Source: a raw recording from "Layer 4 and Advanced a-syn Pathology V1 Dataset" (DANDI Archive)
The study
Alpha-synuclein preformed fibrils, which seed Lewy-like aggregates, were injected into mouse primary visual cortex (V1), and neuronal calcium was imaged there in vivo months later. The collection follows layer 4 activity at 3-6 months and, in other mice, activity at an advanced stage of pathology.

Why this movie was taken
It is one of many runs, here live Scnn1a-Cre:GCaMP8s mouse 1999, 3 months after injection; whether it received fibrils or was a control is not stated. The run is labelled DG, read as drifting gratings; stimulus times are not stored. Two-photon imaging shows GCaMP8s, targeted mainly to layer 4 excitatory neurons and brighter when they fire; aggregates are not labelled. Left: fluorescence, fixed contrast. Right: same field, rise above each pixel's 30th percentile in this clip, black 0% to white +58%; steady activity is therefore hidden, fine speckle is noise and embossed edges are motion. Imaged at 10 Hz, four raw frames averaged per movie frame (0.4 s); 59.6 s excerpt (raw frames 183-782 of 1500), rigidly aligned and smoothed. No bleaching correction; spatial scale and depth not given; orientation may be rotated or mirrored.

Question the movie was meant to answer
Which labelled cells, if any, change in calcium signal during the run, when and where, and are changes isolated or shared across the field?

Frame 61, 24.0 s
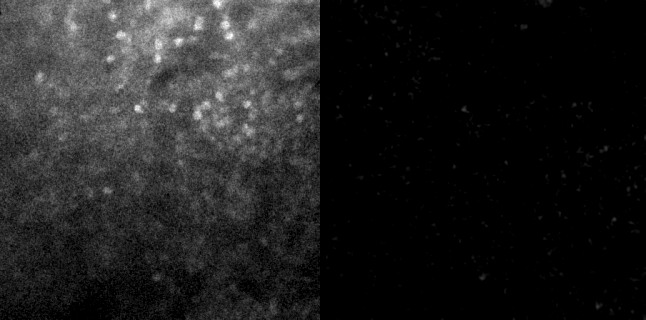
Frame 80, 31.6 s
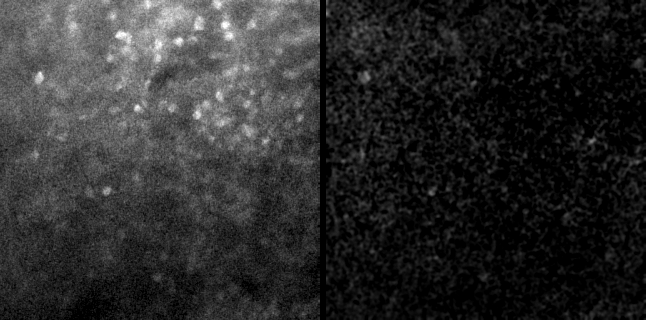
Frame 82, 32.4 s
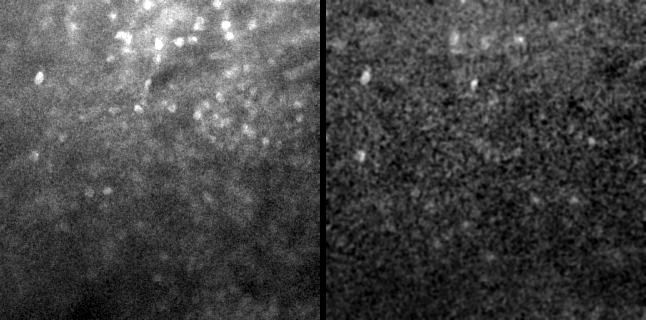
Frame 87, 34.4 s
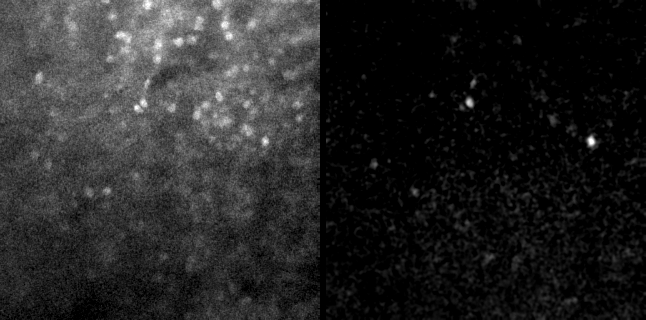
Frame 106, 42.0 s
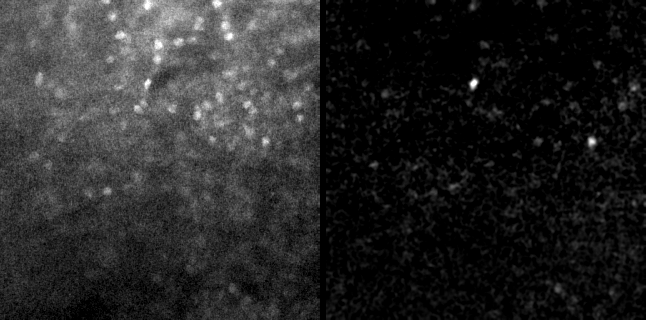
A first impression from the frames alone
The shared signal is sometimes one-sided, and more than once starts on the dense-group side. Seen: at 22.0 s the rise is confined largely to the dense-group side while the opposite side is below baseline, just before the pulse noted at 22.4 s. The notes report the same side leading at 56.8 s. At 40.8 and 47.6 s the background looks stronger on the opposite side. Inference: the pooled signal may contain regional neuropil activity or travelling activity with a preferred origin, perhaps following visual-field representation. A uniform lamp or detector change would not readily do this. A tilt of the tissue relative to the focal plane, or a scan-order effect if the slow scan axis runs across the field, could.

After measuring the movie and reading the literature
Lopsided background glow; its lead fits scan order
The background glow in this mouse visual cortex rises and falls mostly as one but is briefly up to about 9% stronger on one side; a small right-side head start appears in all six recordings from three mice and is probably made by the microscope's scanning order, while the lopsided moments themselves are not.

Tests that could not be run come first: raw 10 Hz onset maps, alignment to gratings or running, a retinotopic map, and an activity-independent channel. The scan axis is unrecorded. The neural origin of the lopsided part is therefore inferred, and one test went against it.

Seen. Most background brightens and dims together (91% of variance), but the reader is right that it is sometimes lopsided. With somata masked, the dense side exceeds the left by 11 percentage points at 22.0 s and 9 at 56.8 s; the left exceeds it by 6 and 4 points at 40.8 and 47.6 s. These are smooth regions. Fifteen of 150 frames differ by more than 5% between sides. All five other movies show similar gradients.

The reader is also right that pulses more than once start on the dense side: 5 of 21 lead by at least 0.2 s on the right and none on the left (p=0.022). The median lead is near zero, and the test has limited power here. I first read this as no preference; pooling the six movies changed that. Image-right leads by a mean 60 ms in 6 of 6 movies from three mice, with no up-down bias. A direction fixed to the image in unmatched fields points to the instrument. Correcting a 0.1 s left-right scan skew, the duration of one raw frame, reduces the lead to 7 ms (p=0.62). Three main leads remain against one. Scan order is thus likely but not demonstrated.

Scan order does not make the lopsidedness. Its estimated ceiling is 3.6% at frame 56, where 9.3% is measured, and all 106 such frames in six movies exceed it. Rigid alignment and smoothing are unlikely to make 5-10% swings (inference), but averaging four raw frames hides their true order. Shift and sharpness differences between halves explain 1% of the gradient.

What remains is diffuse calcium signal or optics. Shared pulses alter soma contrast only 0.35-0.53 as much as pure gain would, in 6 of 6 movies, as diffuse neuropil light should. The regional part, however, scales fine detail almost as gain would in 6 of 6, and cells show no extra side-matched signal. Cell-to-cell scatter argues for activity but firing noise could mimic it. I favour regional neuropil at about 0.6.

Mouse V1 neuropil is known to be coherent with correlation falling gently over distance (PMC5519560); momentary lopsidedness is how that looks in single frames. Nothing here bears on fibrils, since injection status is unknown. The practical lessons are to subtract background locally and to correct scan timing before claiming a direction.

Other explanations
Optical gain (window, fluid or tissue deformation, blood absorption) for the lopsided moments, about 0.22. For: detail-to-background ratio near 1 in 6 of 6 movies. Against: scattered per-cell slopes; haemodynamic GFP changes at locomotion onset are about 1%, far smaller.
Axial motion with focal tilt, about 0.12. For: similarity covaries with the global signal (r -0.33 to -0.61), though brightness may alter that measure. Against: local shift and sharpness differences. No z-stack, not excluded.
Scan order as the whole cause of the lopsided moments, about 0.03. Estimated ceiling 3.6% at frame 56, 0.6% at 103, 1.4% at 120, 1.9% at 143; measured 9.3, -3.3, -3.0, 7.2%. All 106 frames above 5% in six movies exceed the ceiling. The ceiling uses 0.4 s averages, so a very brief flash could exceed it. A left-right slow axis cannot make the up-down gradients.
Neural preferred origin or travelling activity, about 0.05 (given to the lead). For: 5 against 0 in main; three main leads survive skew correction (15.6, 26.8, 57.6 s). Against: same image direction in three mice and loss on skew correction; gradient directions widely spread; rotation index null in 6 of 6.
Uniform additive light leak: contradicted in raw units (slope 0.95, intercept 6). A uniform lamp or detector change gives no gradients.

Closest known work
Nearest: PMC5519560 (opened, passages): mouse V1 layer 2/3 neuropil, OGB and GCaMP6s, gratings. Same: neuropil fluctuations highly coherent across the field, falling gently with distance (about 11% at 200 um). Differs: layer 2/3, trial noise correlations, no single lopsided moments or onset lags in the passages read. Left as new: only a layer 4 GCaMP8s example and the image-fixed lag, which is technical.
PMC12119086 (opened, passages): about 1% haemodynamic signals in V1 GFP controls; not regional maps.
PMC5955878 (opened, passages): V1 neuropil patches in stargazer seizures; different model.
PMC5550430 (opened, passages): drug-induced V1 epileptiform events starting as standing waves; widefield, much larger.
PMC8643497 (opened, passages): striatal fibrils raise activity in somatosensory cortex; cell-based.
PMC8632658 (opened, abstract passage only): propagating waves in barrel cortex; no comparison possible from what was read.
PMC7318612 (not opened; search abstract): axial-motion artefacts and correction.

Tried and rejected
My first reading, 'no consistent leading side', was wrong across movies: medians near zero hid a skewed tail. Scan axis from row versus column banding: 1.476 against 1.485, inconclusive. Cross-correlation lag in x significant in both 3-month movies of this mouse (-0.057 s, p=0.003; -0.082 s, p<0.0025), not in the other four. Its estimates run from -0.001 to -0.082 s, which a single 0.1 s skew does not predict exactly. Rise-phase right-left difference null in main (p=0.66) but significant in the 5-month movie. Pulse-test power is low in main and in the spontaneous run (16% for 0.2 s). First detail-gain estimator dropped because its gain control returned 1.3-2.4 instead of 1, replaced in a check. Raw 10 Hz, running and stimulus records unavailable.

